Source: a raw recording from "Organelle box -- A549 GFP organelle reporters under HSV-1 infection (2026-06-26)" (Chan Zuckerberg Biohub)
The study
Live A549 human lung adenocarcinoma cells, each well carrying one GFP-tagged organelle marker, are left uninfected or infected with mCherry-tagged herpes simplex virus 1 at MOI 3. They are imaged on a spinning-disk confocal every 3 h.

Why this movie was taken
It is one of 9 uninfected control fields from well A3, for comparison with 32 infected fields (wells B3, C3) with the same marker; no virus was added here. Fields of one well may overlap and are not independent replicates. Four panels show one field: top left, GFP-tagged SLC3A2, a plasma membrane marker (maximum projection, which may not span the whole cell depth); top right, label-free phase, reconstructed from brightfield, one plane; bottom left, the viral mCherry channel, one plane; bottom right, Hoechst (DNA), one plane. There are 7 frames, at 0, 3, 6, 9, 12, 15 and 18 h after virus was added to the infected wells; 0.352 µm per pixel. Cells can move, divide or detach unseen between frames. Contrast is fixed, fluorescence is shown with gamma 0.7, and the brightest parts can saturate. Bleaching, drift and focus are not corrected.

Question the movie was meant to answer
How do cell shape, number, nuclei and the SLC3A2 signal behave over 18 h without virus, as a baseline for the infected wells?

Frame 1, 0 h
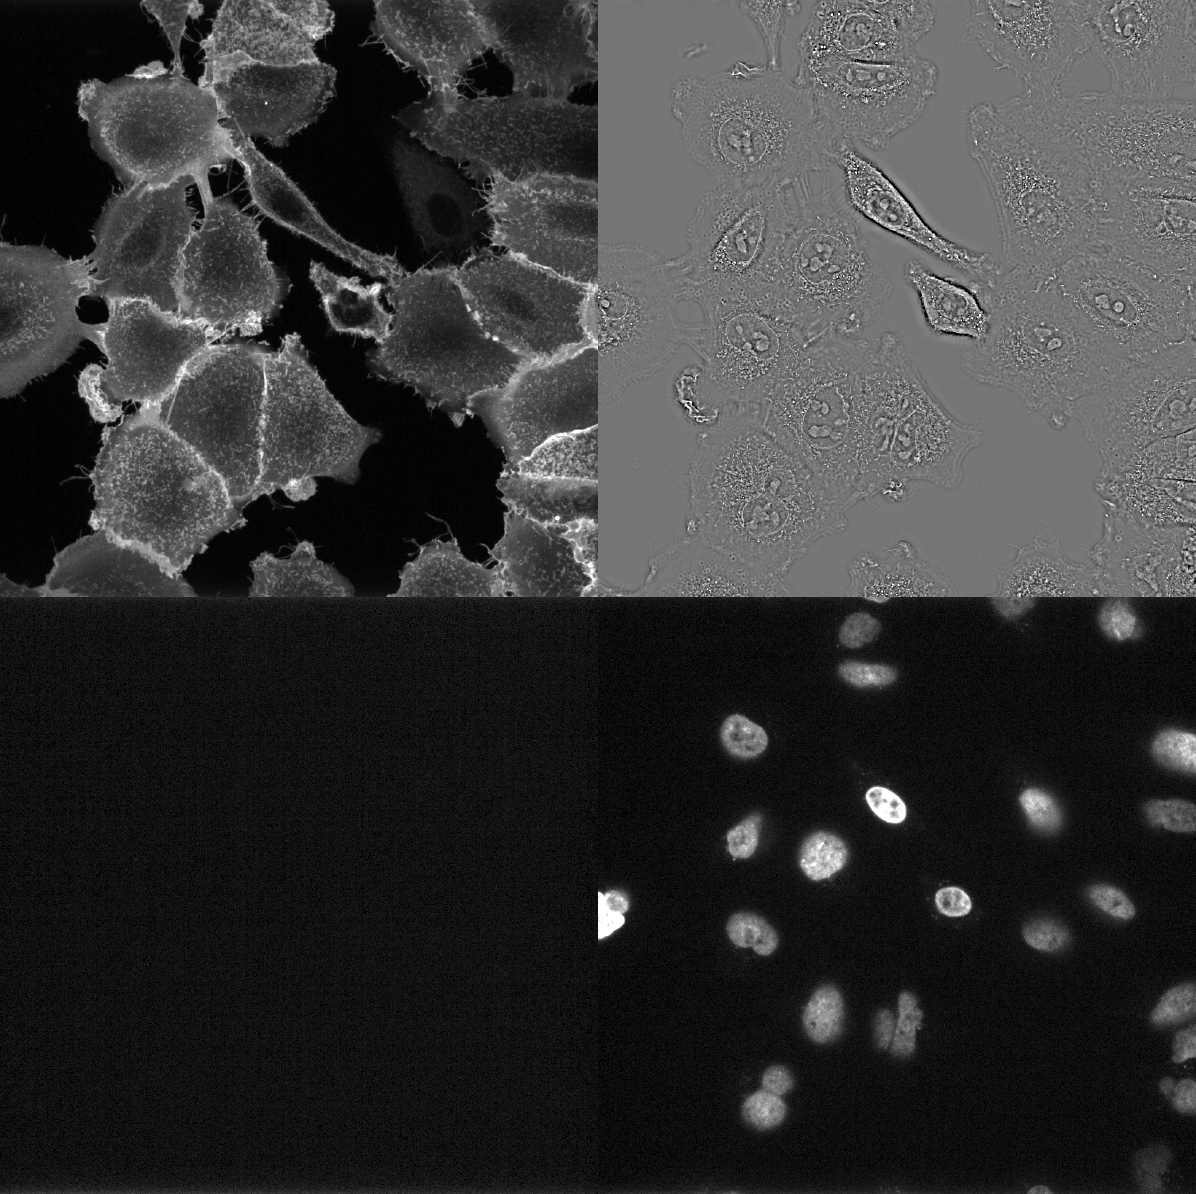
These A549 cells, an epithelial lung adenocarcinoma line, are healthy-looking at the start and grow as flat, subconfluent islands with bare substrate to spread into. SLC3A2 (CD98hc) is known from other work to escort amino-acid transporters such as LAT1 to the surface (PMC10562705) and to bind β-integrins (PMC3879186), so its GFP tag reports the plasma membrane. Here it marks short, microvillus-like projections across the cell tops and fine filopodia or retraction fibres at free edges. It is strongest along cell–cell borders, probably because two membranes meet there edge-on and project together.

Cells differ from the outset. One spread cell carries very little SLC3A2 and shows a dark nucleus, probably from low tag expression. A spindle-shaped cell and a small angular neighbour, nuclei about 41 µm apart, are compact and high-contrast in phase, with small, Hoechst-bright nuclei; they may be stressed, poorly spread or recently divided. A broad, flat cell cut by the field margin carries saturated Hoechst signal with a small rounded lobe, possibly polyploid. A membrane-rich crescent beside one island looks like a cell remnant. Most other nuclei are oval with clear nucleoli, while some are lobed or paired, and one large cell holds a cluster of two, probably three, pressed nuclei. This fits an aneuploid cancer line. No clear mitotic figure is visible.

The mCherry channel is dark, as expected without virus. The coming 18 h will show how much movement, division, death and membrane change occurs without infection.

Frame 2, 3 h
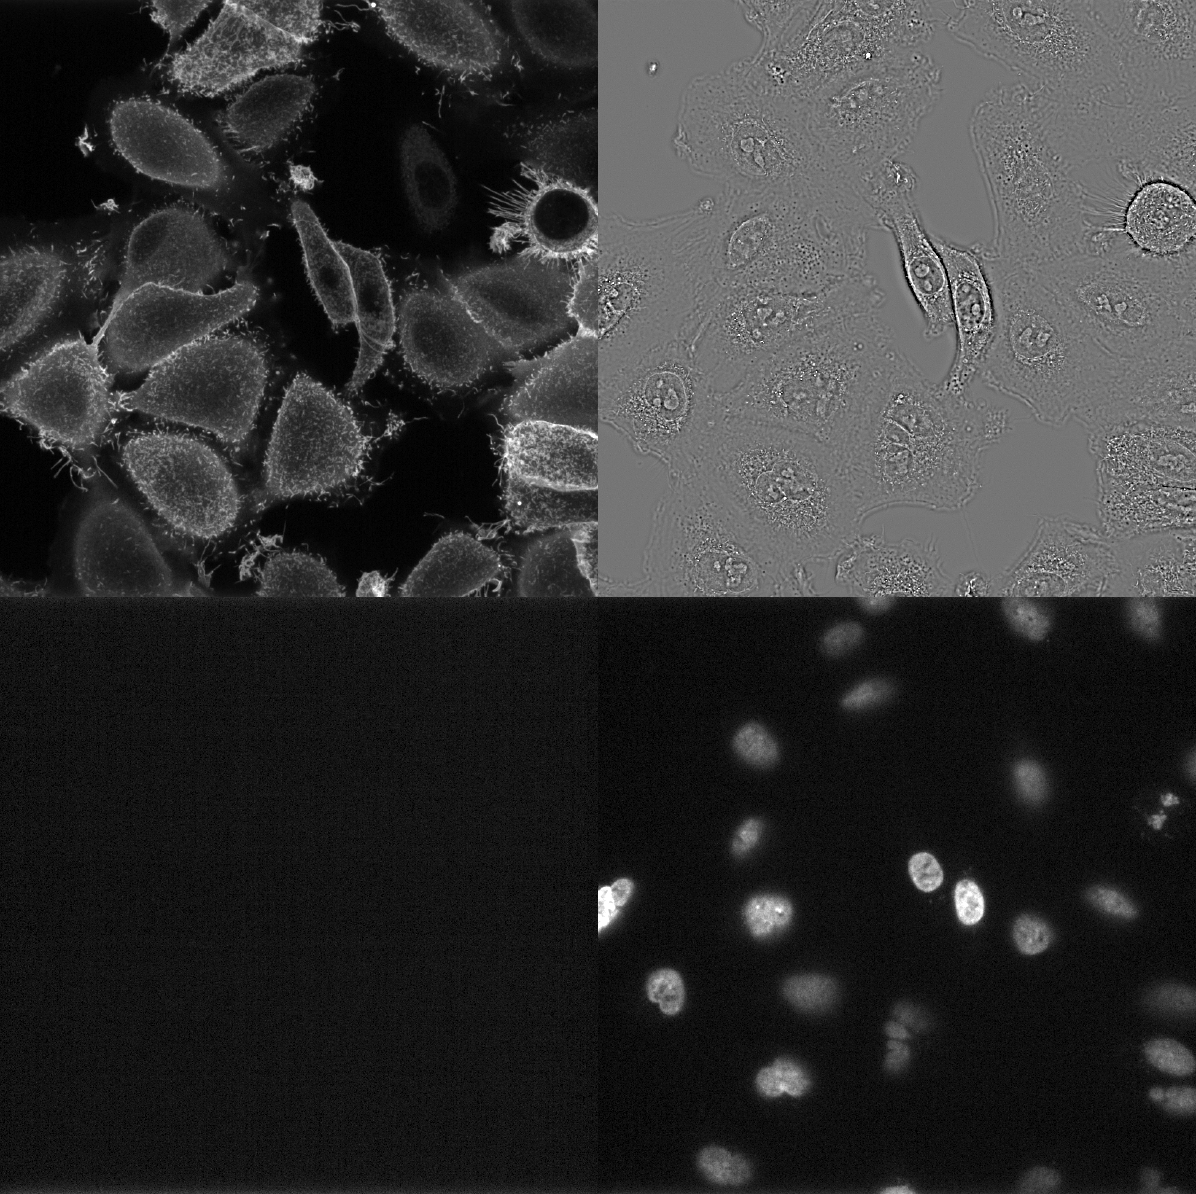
These cells stay attached and motile, and one has rounded up, probably for mitosis. At the field's edge it has become a phase-bright-rimmed ball ringed by SLC3A2, with long retraction fibres anchoring it where it had been spread. Its Hoechst signal is two small clumps about 8 µm apart with specks rather than an intact nucleus, so condensed chromosomes cut by a single plane, or separating chromatids, seem likely, though abnormal mitosis or early apoptosis is not excluded.

The two compact cells now lie side by side, both elongated, with nuclei about 18 µm apart instead of 41. Nearest-position matching moves the spindle-shaped cell about 27 µm, but the larger, brighter nucleus is now on the far side, so it probably travelled past its neighbour, about 45 µm. Either way the neighbour has spread and elongated, which weakens my suggestion that it was stressed; sister cells remain possible. Nuclei in the central island have also shifted, probably as cells crawl past one another.

SLC3A2 now outlines narrower domes with weaker shared borders, but phase still shows broad lamellae, so the projection probably sampled a higher depth and missed basal membrane; this is not retraction. The membrane-rich crescent is gone, its fate unseen.

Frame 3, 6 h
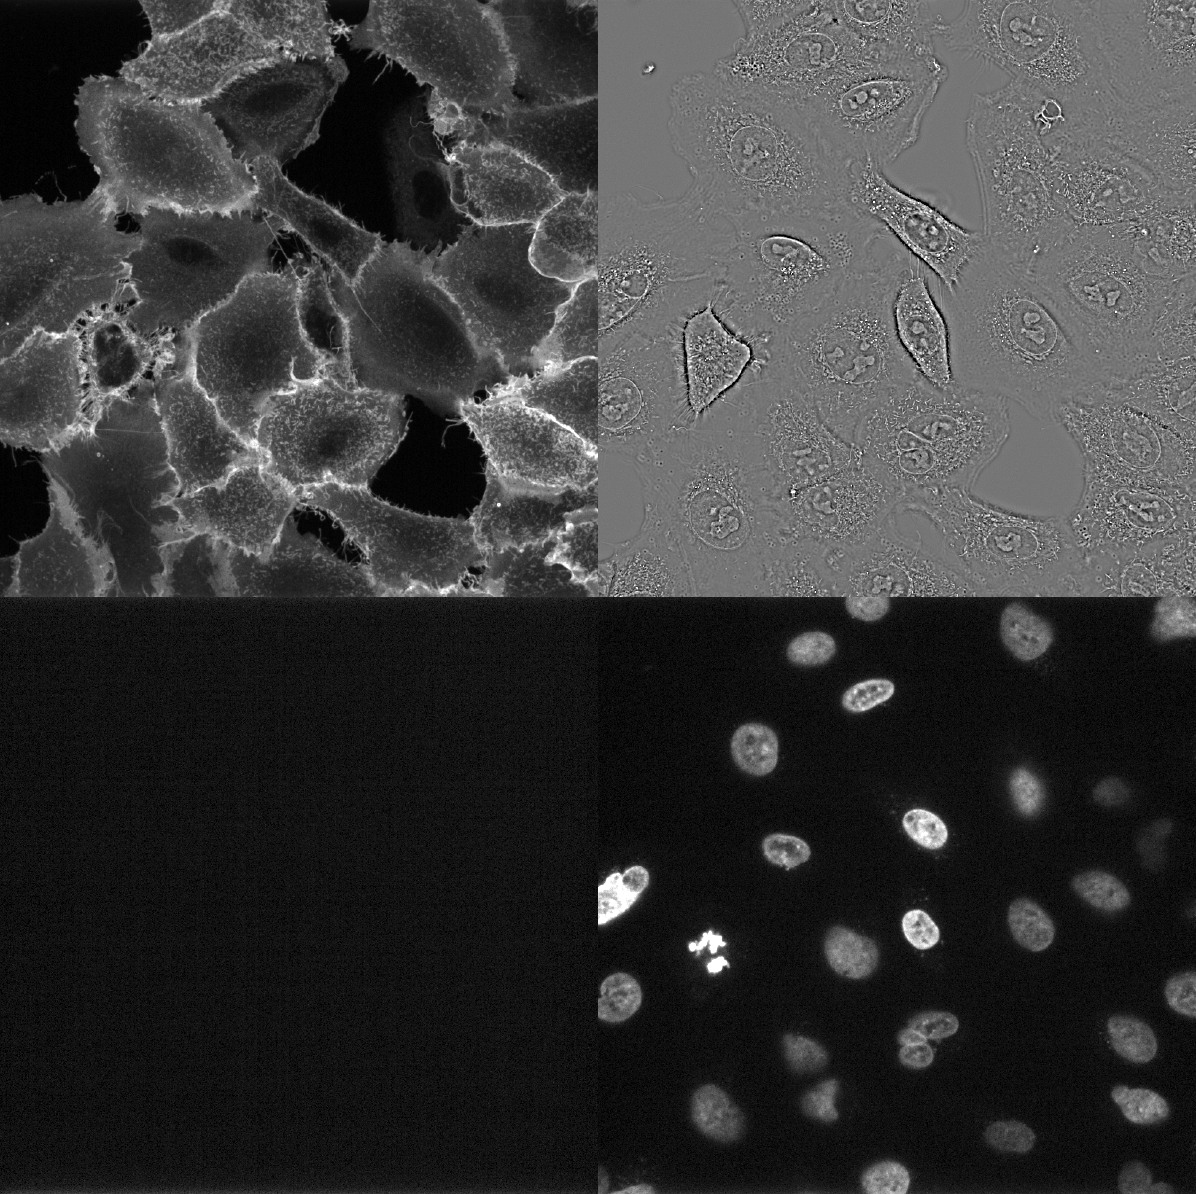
The uninfected cells keep dividing. The rounded cell from 3 h has been replaced by two small, adjoining cells outlined by SLC3A2, each with a dim nucleus, so it was very probably mitotic and its daughters have respread. In the lower central island, one cell with a bilobed or paired nucleus seems to have given rise to two smaller neighbours, suggesting a division between frames. A cell farther left has pulled its body inward, leaving SLC3A2-rich retraction fibres, and its Hoechst signal is intensely condensed into irregular clumps. Prometaphase is likely, but abnormal mitosis or early apoptosis could look similar.

The two compact cells have moved apart, their nuclei now about 35 µm from each other rather than 18. Their side-by-side contact was temporary, although fine fibres still bridge the gap. The large central cell clearly holds three nuclear bodies.

SLC3A2 again fills broad lamellae and shared borders while phase footprints change little, supporting a sampling-depth cause for the narrow domes at 3 h.

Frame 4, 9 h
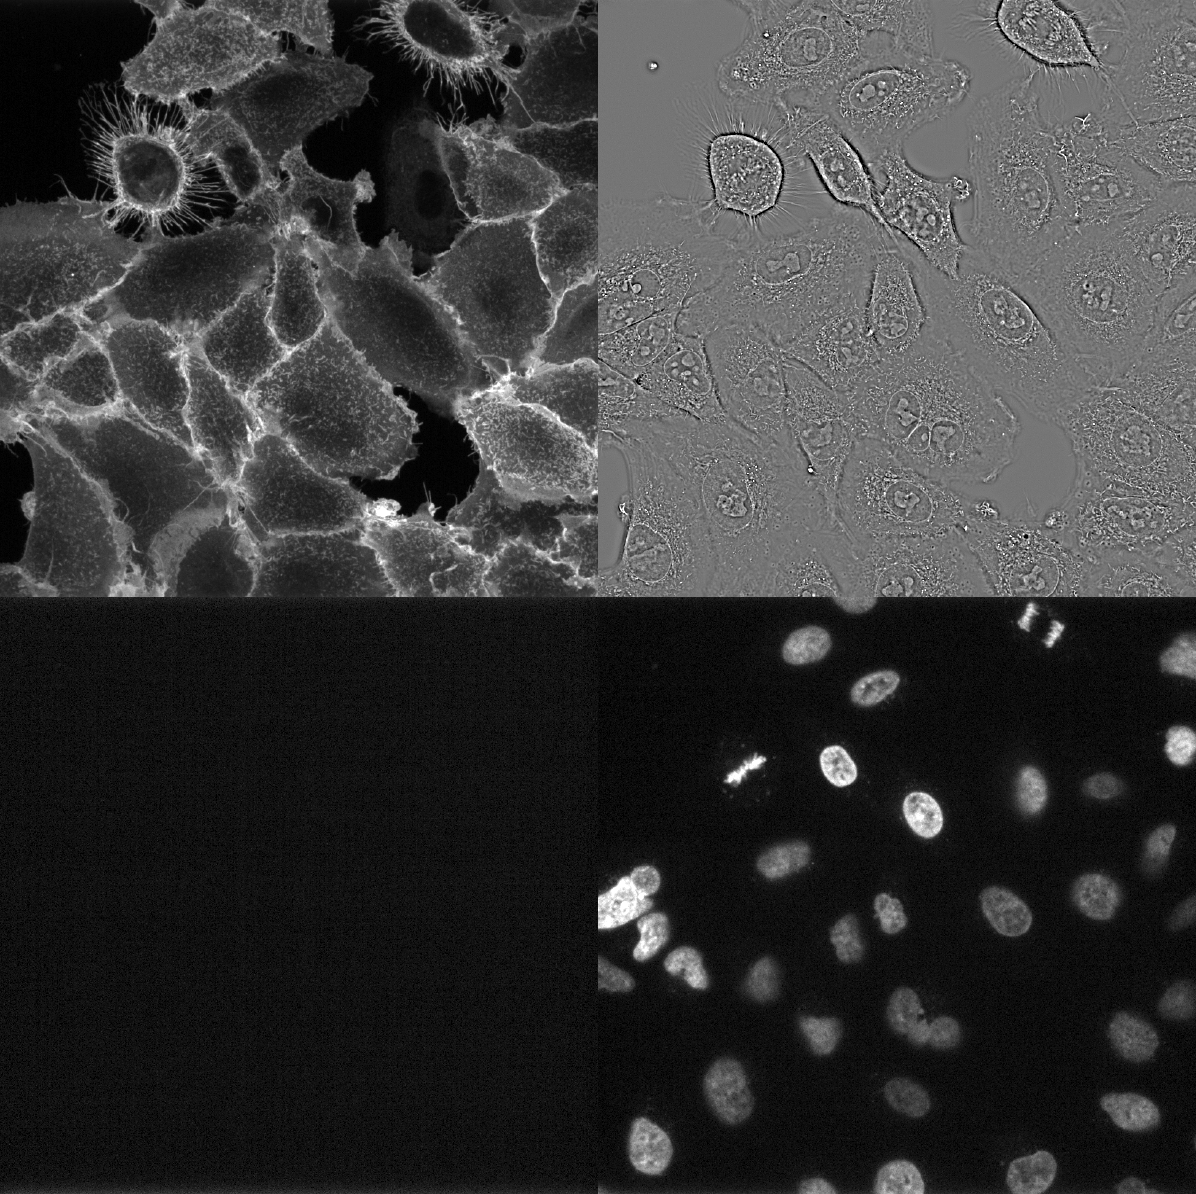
Division is now the dominant process in this uninfected field. Two cells that were flat at 6 h have rounded inside rings of SLC3A2-rich retraction fibres: one holds a metaphase plate seen edge-on, the other two parallel anaphase chromatid sets about 11 µm apart. Rounding is known to come from raised cortical tension and hydrostatic pressure (PMC4148660), with fibres left attached at old adhesion sites, probably guiding respreading. SLC3A2 still marks the rounded surfaces.

The clumped-chromatin cell from 6 h has been replaced by two adjoining cells with reformed, bean-shaped nuclei, so it was very probably in prometaphase, not apoptosis. Beside the central island, two small cells with irregular nuclei lie where one larger nucleus sat, suggesting another division unseen between frames.

The compact pair touches end to end again, nuclei about 34 µm apart. If the cells kept their order, both moved nearly 40 µm; nuclear size and nucleoli instead suggest that the larger stayed put while the smaller crawled about 65 µm past it. The trinucleate cell persists without dividing, and mCherry stays dark.

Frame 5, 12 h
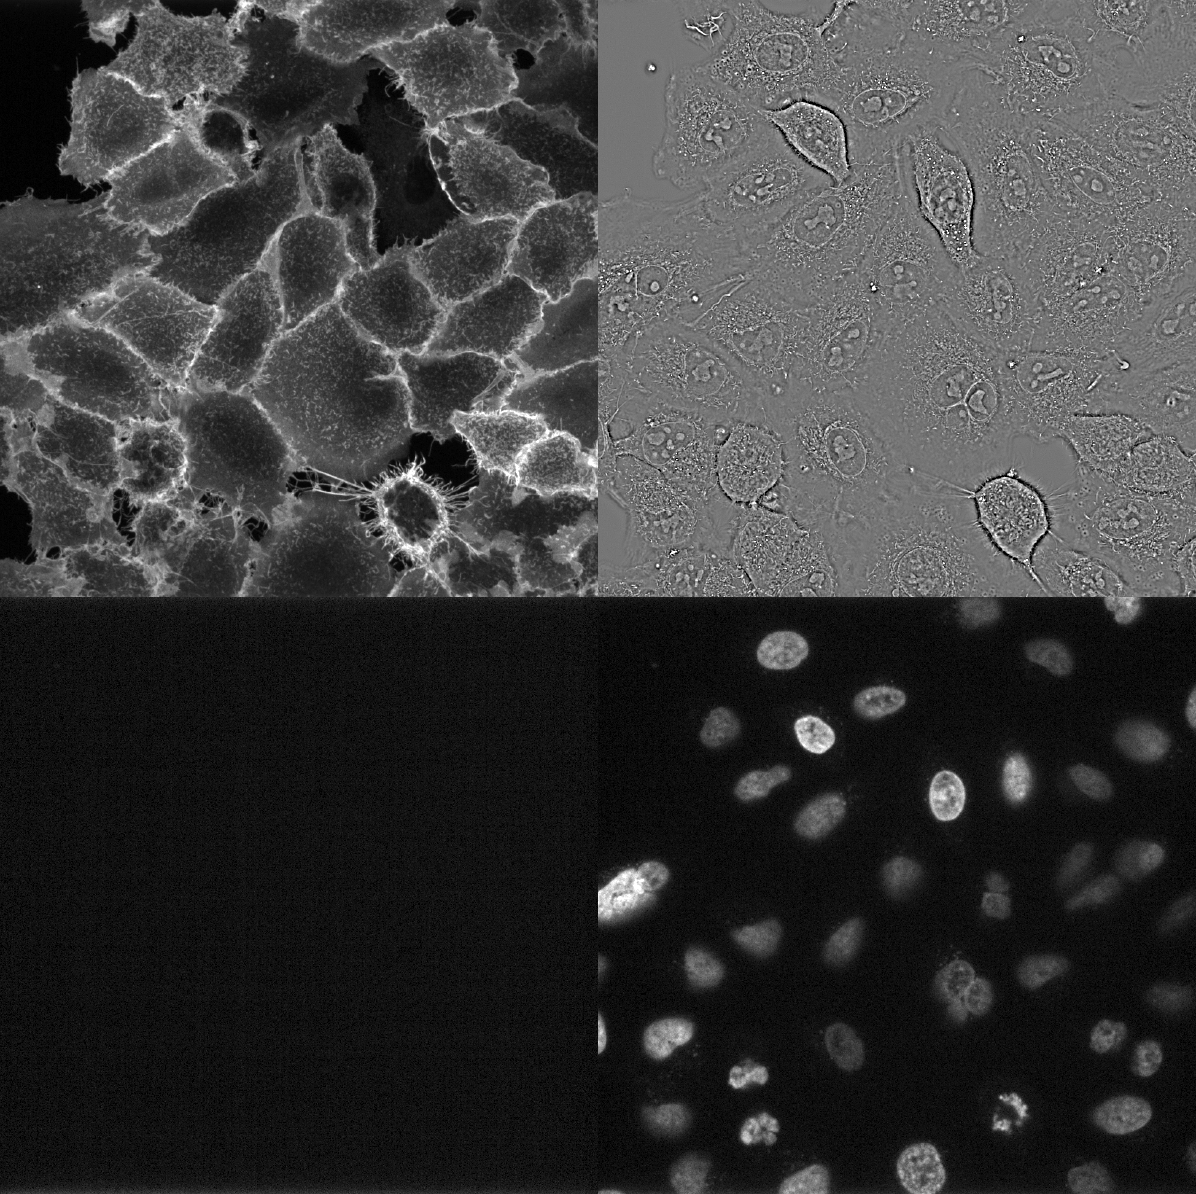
The mitoses caught at 9 h have very probably finished, and their daughters have respread quickly. Where the metaphase cell stood, two flat neighbours have intact nuclei about 24 µm apart and now cover formerly bare substrate. Two more flat cells occupy the anaphase site. Within 3 h, adhesion and lamellae have been rebuilt, probably guided by the retraction fibres, and SLC3A2 outlines the new shared borders.

Division continues. Another rounded, fibre-ringed cell has its chromatin in a hollow rosette, fitting prometaphase or a metaphase plate seen end-on. At lower left, two compact, lobed, textured nuclei about 19 µm apart replace one large nucleus, probably sisters leaving telophase. Two SLC3A2-bright small cells near the other edge also look like recent sisters. Above them, two large flat neighbours have each apparently been replaced by two smaller cells, their nuclei about half the parental area, so both probably divided and respread unseen between frames.

Proliferation and spreading are narrowing several gaps, while small ones open at lower left. The compact pair has separated again (nuclei about 51 µm apart). The trinucleate cell remains undivided.

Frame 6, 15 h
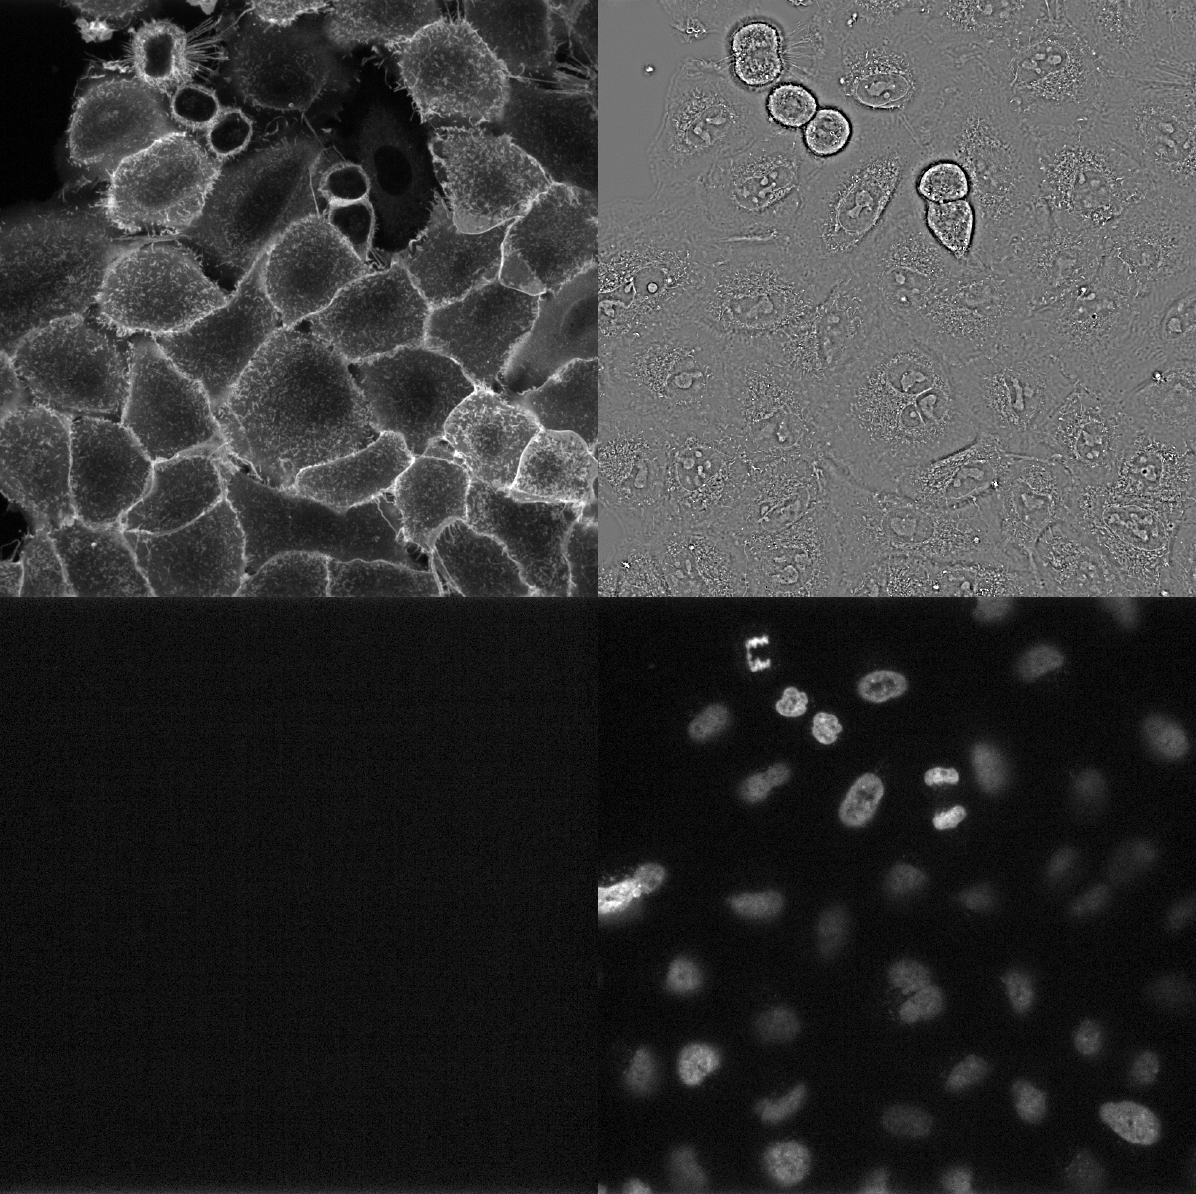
Mitosis has moved to the upper islands, where both cells of the spindle-shaped pair appear to have divided within the same 3 h. Each has been replaced by two rounded cells pressed together, with compact chromatin masses about 15 µm apart. One pair's masses are parallel bars, fitting telophase; the other's are lobed and probably decondensing. SLC3A2 lines the new membrane between daughters. This argues against lasting stress as the reason for the parents' compact shape, and the near-synchrony fits, but does not prove, that the parents were sisters.

A flat cell above them has rounded and elongated on retraction fibres. Its bracket-shaped chromatin, two sets about 8 µm apart, suggests anaphase, with a possible link between the separating sets.

The 12 h rosette cell has probably given two spread daughters, with nuclei about 25 µm apart. Respreading at lower left has largely closed the gaps into a continuous sheet. The trinucleate cell remains undivided. Sharper apical microvilli and blurrier flat nuclei suggest higher sampling, not membrane remodelling.

